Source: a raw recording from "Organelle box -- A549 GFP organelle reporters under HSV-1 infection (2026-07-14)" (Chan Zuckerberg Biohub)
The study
Live A549 human lung adenocarcinoma cells, each well carrying one GFP-tagged organelle marker, are left uninfected or infected with mCherry-tagged herpes simplex virus 1 (HSV-1) at MOI 3 and imaged every 3 h on a spinning-disk confocal.

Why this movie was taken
It is one field of an uninfected control well (A5), one of 18 control fields with this marker, for comparison with 32 infected fields. Nobody chose it for what it shows. Four panels show the same field. Top left: GFP-tagged PNPLA2, listed as a lipid droplet marker, as a maximum projection that may not span the cells' whole depth. Top right: label-free phase reconstructed from brightfield, one plane. Bottom left: the virus's mCherry channel, one plane; no virus was added to this well. Bottom right: Hoechst (DNA), one plane. Seven frames, 0 to 18 h after virus was added to the infected wells; 0.351 µm per pixel. Cells can move, divide or detach unseen between frames. Fluorescence is shown at fixed contrast with gamma 0.7, and the brightest parts can saturate. No correction for bleaching, drift or focus was added.

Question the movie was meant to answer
Without virus, what do the PNPLA2-GFP signal, the cells and their nuclei look like over 18 h, as a baseline for the infected wells?

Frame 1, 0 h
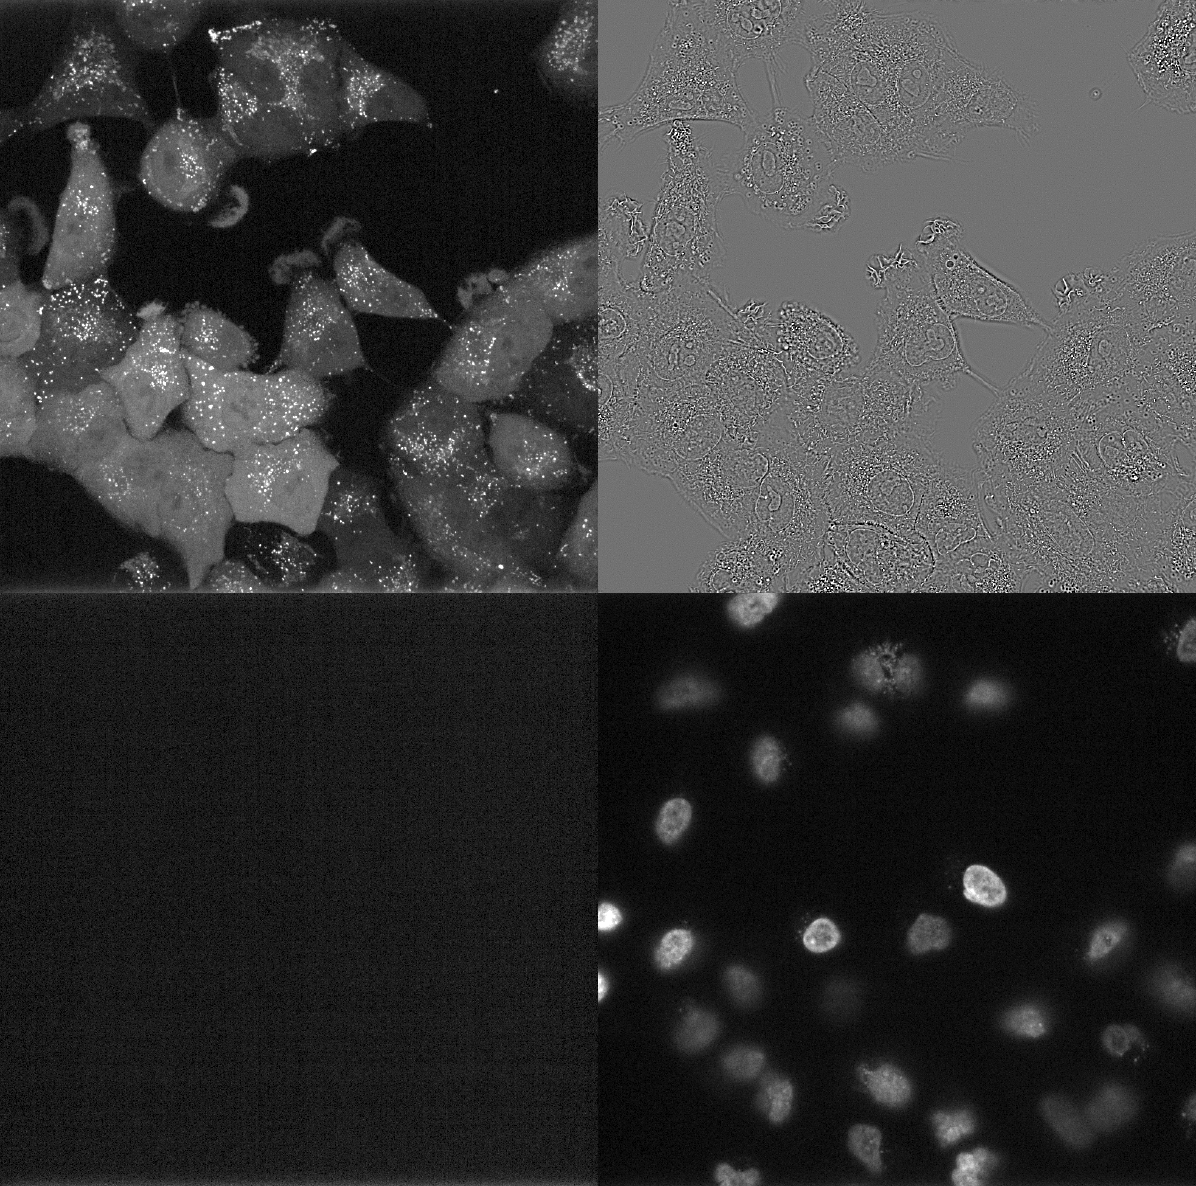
These A549 lung carcinoma cells store surplus fatty acids as triglyceride in lipid droplets, and PNPLA2 (adipose triglyceride lipase, ATGL) starts its release. In other cells, PNPLA2 reaches the droplet surface largely through the ER and cleaves the first fatty acid, with CGI-58 activating it and G0S2 restraining it; the products feed mitochondria, membranes and signalling. PNPLA2-GFP therefore reports where the lipase sits, not how fast it works or how much fat a cell holds. This well shows how that distribution drifts without virus, so that HSV-1 effects can be separated from ordinary growth, feeding and imaging stress.

At the start the cells are mostly spread and attached, in patches with open space between them. PNPLA2-GFP splits between bright puncta, probably droplets, often clustered beside the nucleus, and a diffuse pool. That pool varies strongly between neighbours: one cell at the lower edge has many puncta and almost no haze, suggesting uneven expression or recruitment. Ruffled crescents at free cell margins carry diffuse GFP but few puncta, probably thin protrusions that exclude droplets, although shed fragments are possible. Nuclei look interphase, several lobed or indented, with no clear mitotic figures. The mCherry channel shows no viral signal, as expected.

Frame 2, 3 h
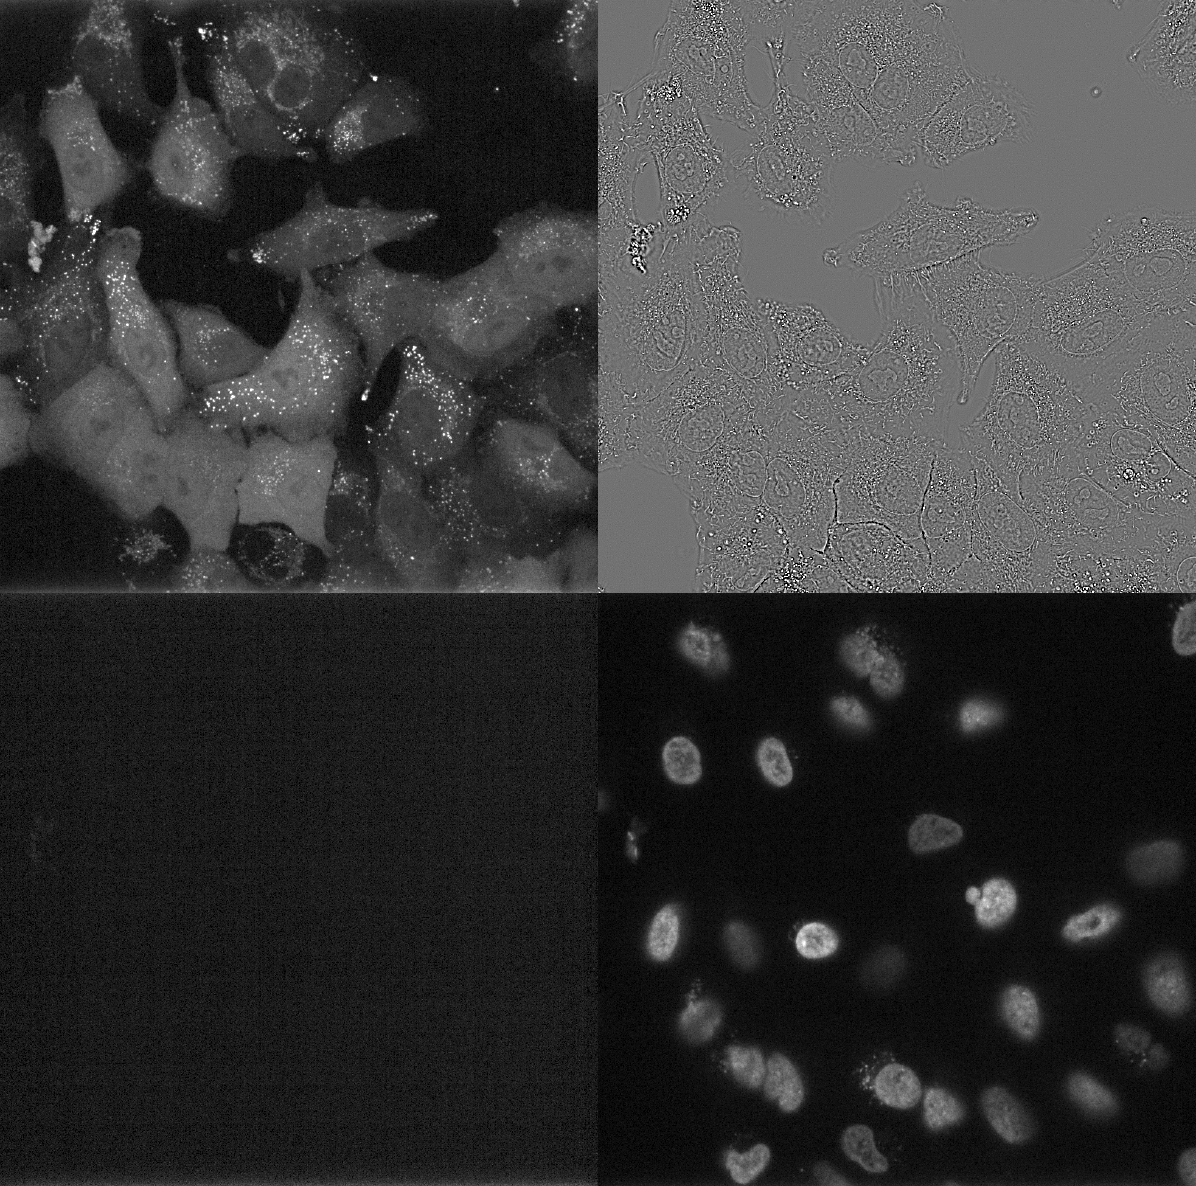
The cells are migrating and respreading into the open spaces, as motile A549 cells do in sparse culture. The ruffled crescents at free margins are gone, and one cell now stretches across the gap with puncta gathered at both tips. Resorbed ruffles fit this best, although shed fragments could have drifted off.

PNPLA2-GFP is leaving bright puncta across the field. The brightest puncta roughly halve in number (about 580 to 270) although the cells cover more ground, whereas the diffuse pool dims only about 14%; even dimming of that size would leave about 480, so bleaching alone is unlikely. Cells differ: the upper binucleate cell and the lower angular cell lose most of theirs, the latter keeping a finer cluster by its nucleus, while the central cell keeps about three quarters. Lipolysis may have shrunk droplets, or the lipase may have left them; imaging depth could also contribute. In the binucleate cell, GFP now outlines both nuclei within a perinuclear network, consistent with an ER pool.

Several nuclei that looked lobed at 0 h now appear smooth and oval, so that shape was at least partly focus. One nucleus has a small bud, possibly a micronucleus. A clump at the left that is weakly visible in mCherry is probably autofluorescent debris, not virus.

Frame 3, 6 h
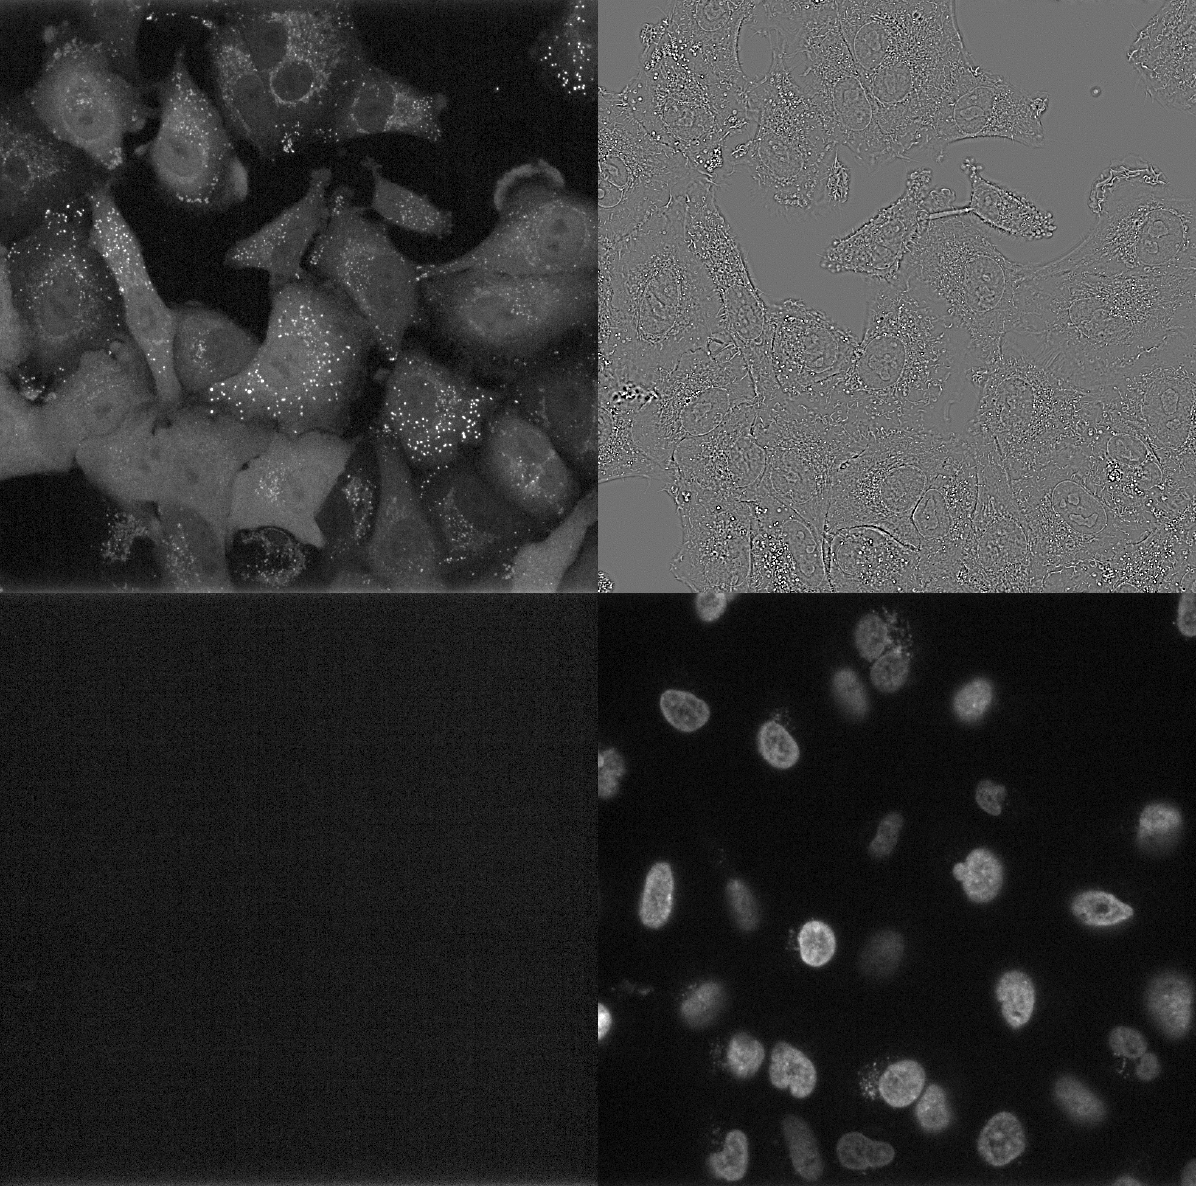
The cell that had stretched across the gap has divided. Two smaller cells, each with a small nucleus, now lie where there was one, joined by a thin straight bridge in phase. Mitosis and furrowing therefore fell between frames, and the pair is probably in late cytokinesis, with nuclei re-formed and abscission still to come. Both daughters carry diffuse PNPLA2-GFP and modest puncta but almost none of the brightest; the parent's clusters at its tips have dispersed, dimmed or left the imaged depth.

The lower angular cell still holds a cluster of fine puncta by its nucleus, but these are fewer and dimmer than at 3 h and none of its brightest remain. Its PNPLA2 puncta are therefore still declining, with no sign of recovery, although its diffuse pool also dims and imaging depth may contribute. The central cell and its right-hand neighbour keep large bright puncta, so the loss remains specific to certain cells. A new ruffle rims the free edge of a right-hand cell, supporting ruffles as transient protrusions.

The budded nucleus still carries its bud, so a nuclear bleb is as plausible as a micronucleus. The weak mCherry clump has gone, which fits loose debris.

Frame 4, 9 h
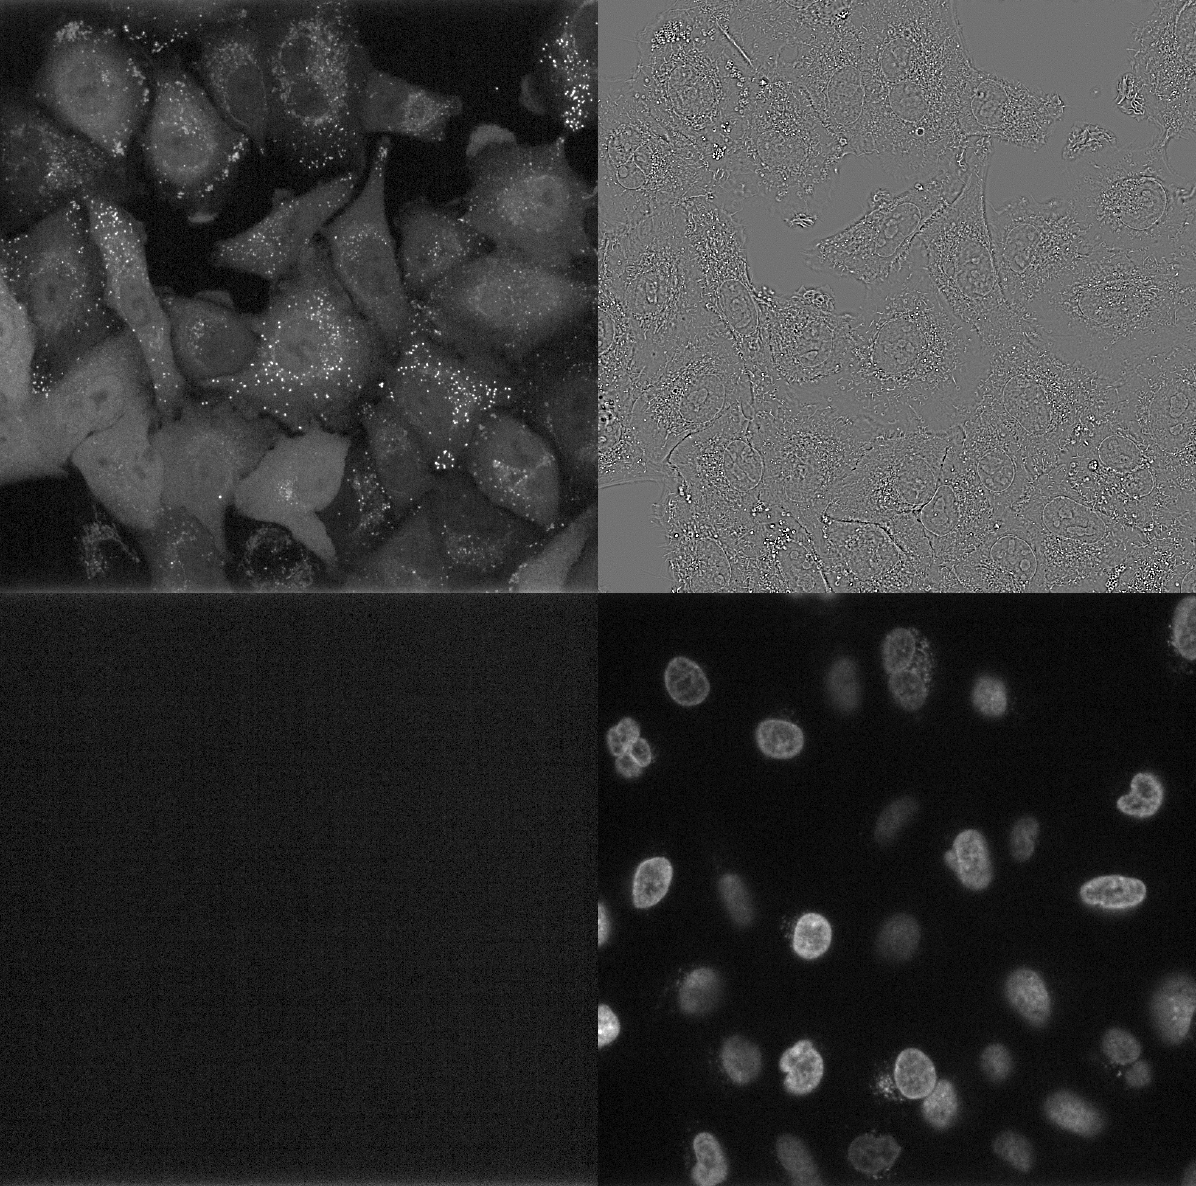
The two daughters have come apart and are respreading. Their straight bridge is no longer visible, so abscission has probably finished; the right daughter has settled against its neighbours, while the left has lengthened. The cell with the budded nucleus has pushed a tapered process up between them. The right daughter's PNPLA2-GFP puncta, which lay along one side, now sit beside its nucleus; neither daughter has gained many, so this looks more like repositioning during respreading than new recruitment.

A second division probably occurred unseen in the lower right, where two small nuclei in small cells, each less than half the former area, have replaced one larger nucleus. The control cells are therefore still cycling.

The central cell keeps its many large puncta at about the same distance from the nucleus. The upper binucleate cell's stay spread through its perinuclear network, while the angular cell's cluster has shrunk further into a tight spot by its nucleus. The change in PNPLA2 distribution thus differs between neighbours.

At the left, a nucleus clearly shows several rounded lobes, perhaps from faulty chromosome segregation. Cytoplasmic Hoechst specks persist beside several nuclei, possibly dye in lysosomes or mitochondrial DNA; without virus, they belong to the baseline.

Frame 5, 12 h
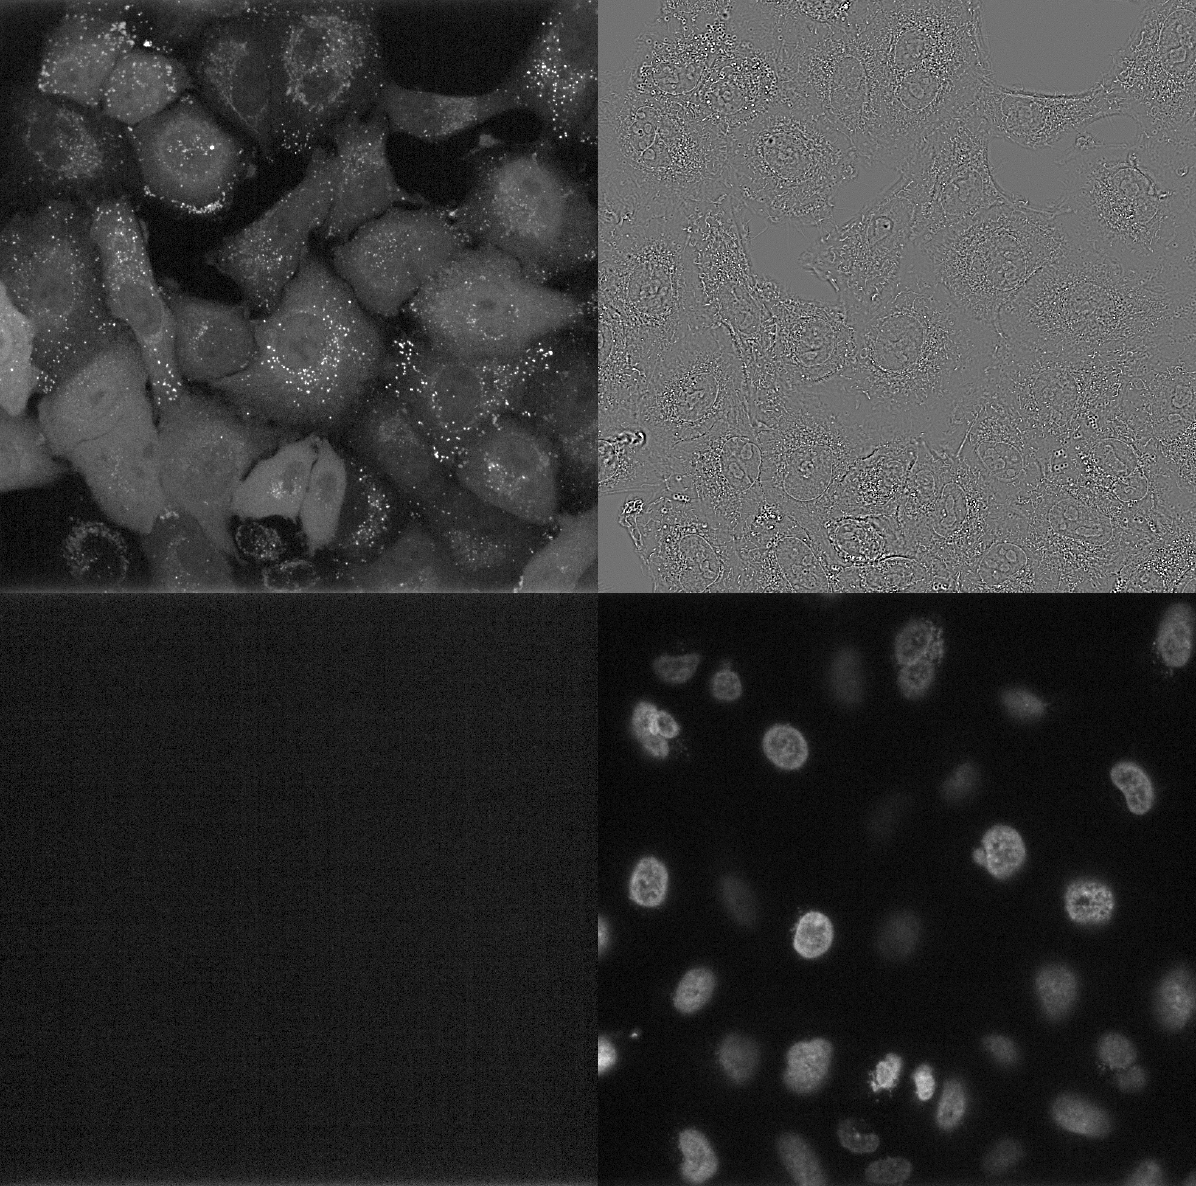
Cell division now dominates: three cells probably divided unseen since 9 h. At the upper left and in the bright lower cell, two small nuclei in adjoining cells replace one larger nucleus. A dim cell near the lower edge shows the same change. The bright cell's daughters have the most compact, Hoechst-bright nuclei, so they probably left mitosis most recently.

PNPLA2-GFP puncta pass through division differently from cell to cell. Both upper-left daughters carry many, whereas the bright cell's single cluster lies mainly in its left daughter, along with the Hoechst specks. This suggests that organelles near the nucleus can be inherited unevenly, though imaging depth may contribute.

The budded cell has withdrawn its tapered process and broadened, while the right daughter from 6 h has apparently moved past it, as expected of motile cells. The central cell's puncta form a clearer perinuclear ring; its right neighbour's lie mostly at the periphery. The left nucleus remains multilobed, supporting a real abnormality. Viral mCherry remains absent.

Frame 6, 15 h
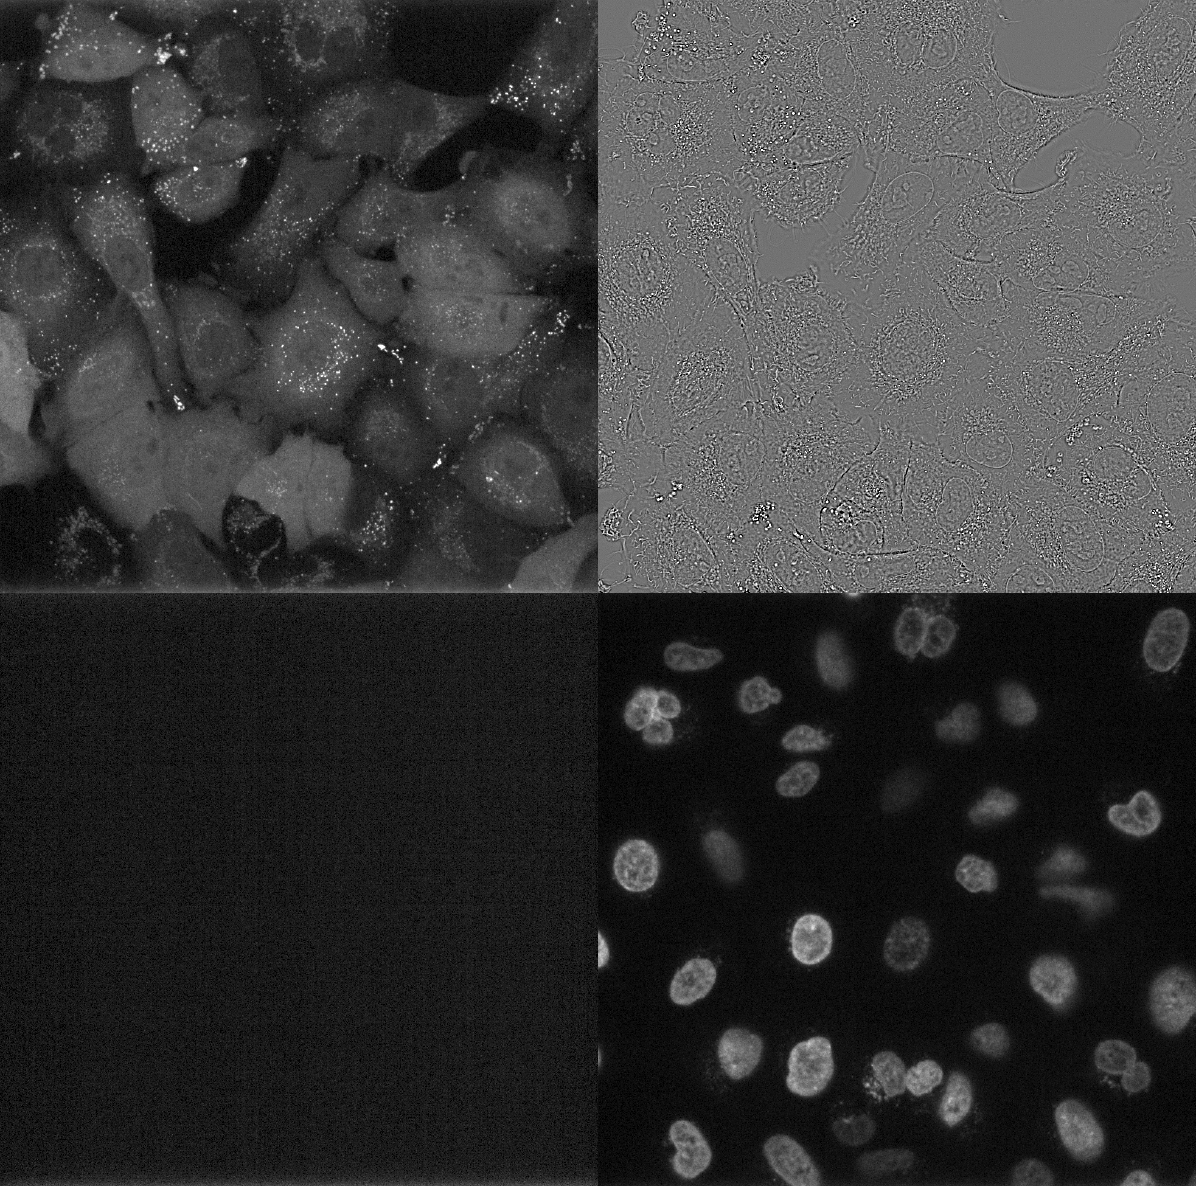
Three more cells probably divided between frames. The round cell near the upper left, the budded cell and its right-hand neighbour are each replaced by two smaller cells and nuclei; the round cell's two nuclei each carry about half its earlier Hoechst signal, as expected after equal chromosome segregation. The neighbour's coarse, mottled chromatin at 12 h may have been prophase; its daughters now meet along a straight border. The budded cell's division shows its abnormal nucleus did not block mitosis, but the bud's fate is unclear. Another bud now projects from a nucleus at the upper left, probably in a daughter of the earlier division there. The central cell's chromatin looks mottled, possibly early prophase, although sharper focus could also show this.

The bright lower cell's daughters have flattened, and their nuclei have enlarged and dimmed, as expected when chromatin decondenses in early G1. Hoechst specks still lie mainly with the left daughter.

The central cell keeps its perinuclear PNPLA2-GFP ring, but its right neighbour has lost most of its large puncta without dividing. Its nucleus remains in view, so wholesale cell loss is excluded; lipolysis, lipase redistribution or depth could explain the loss.

The left nucleus keeps its several rounded lobes. Viral mCherry remains absent.

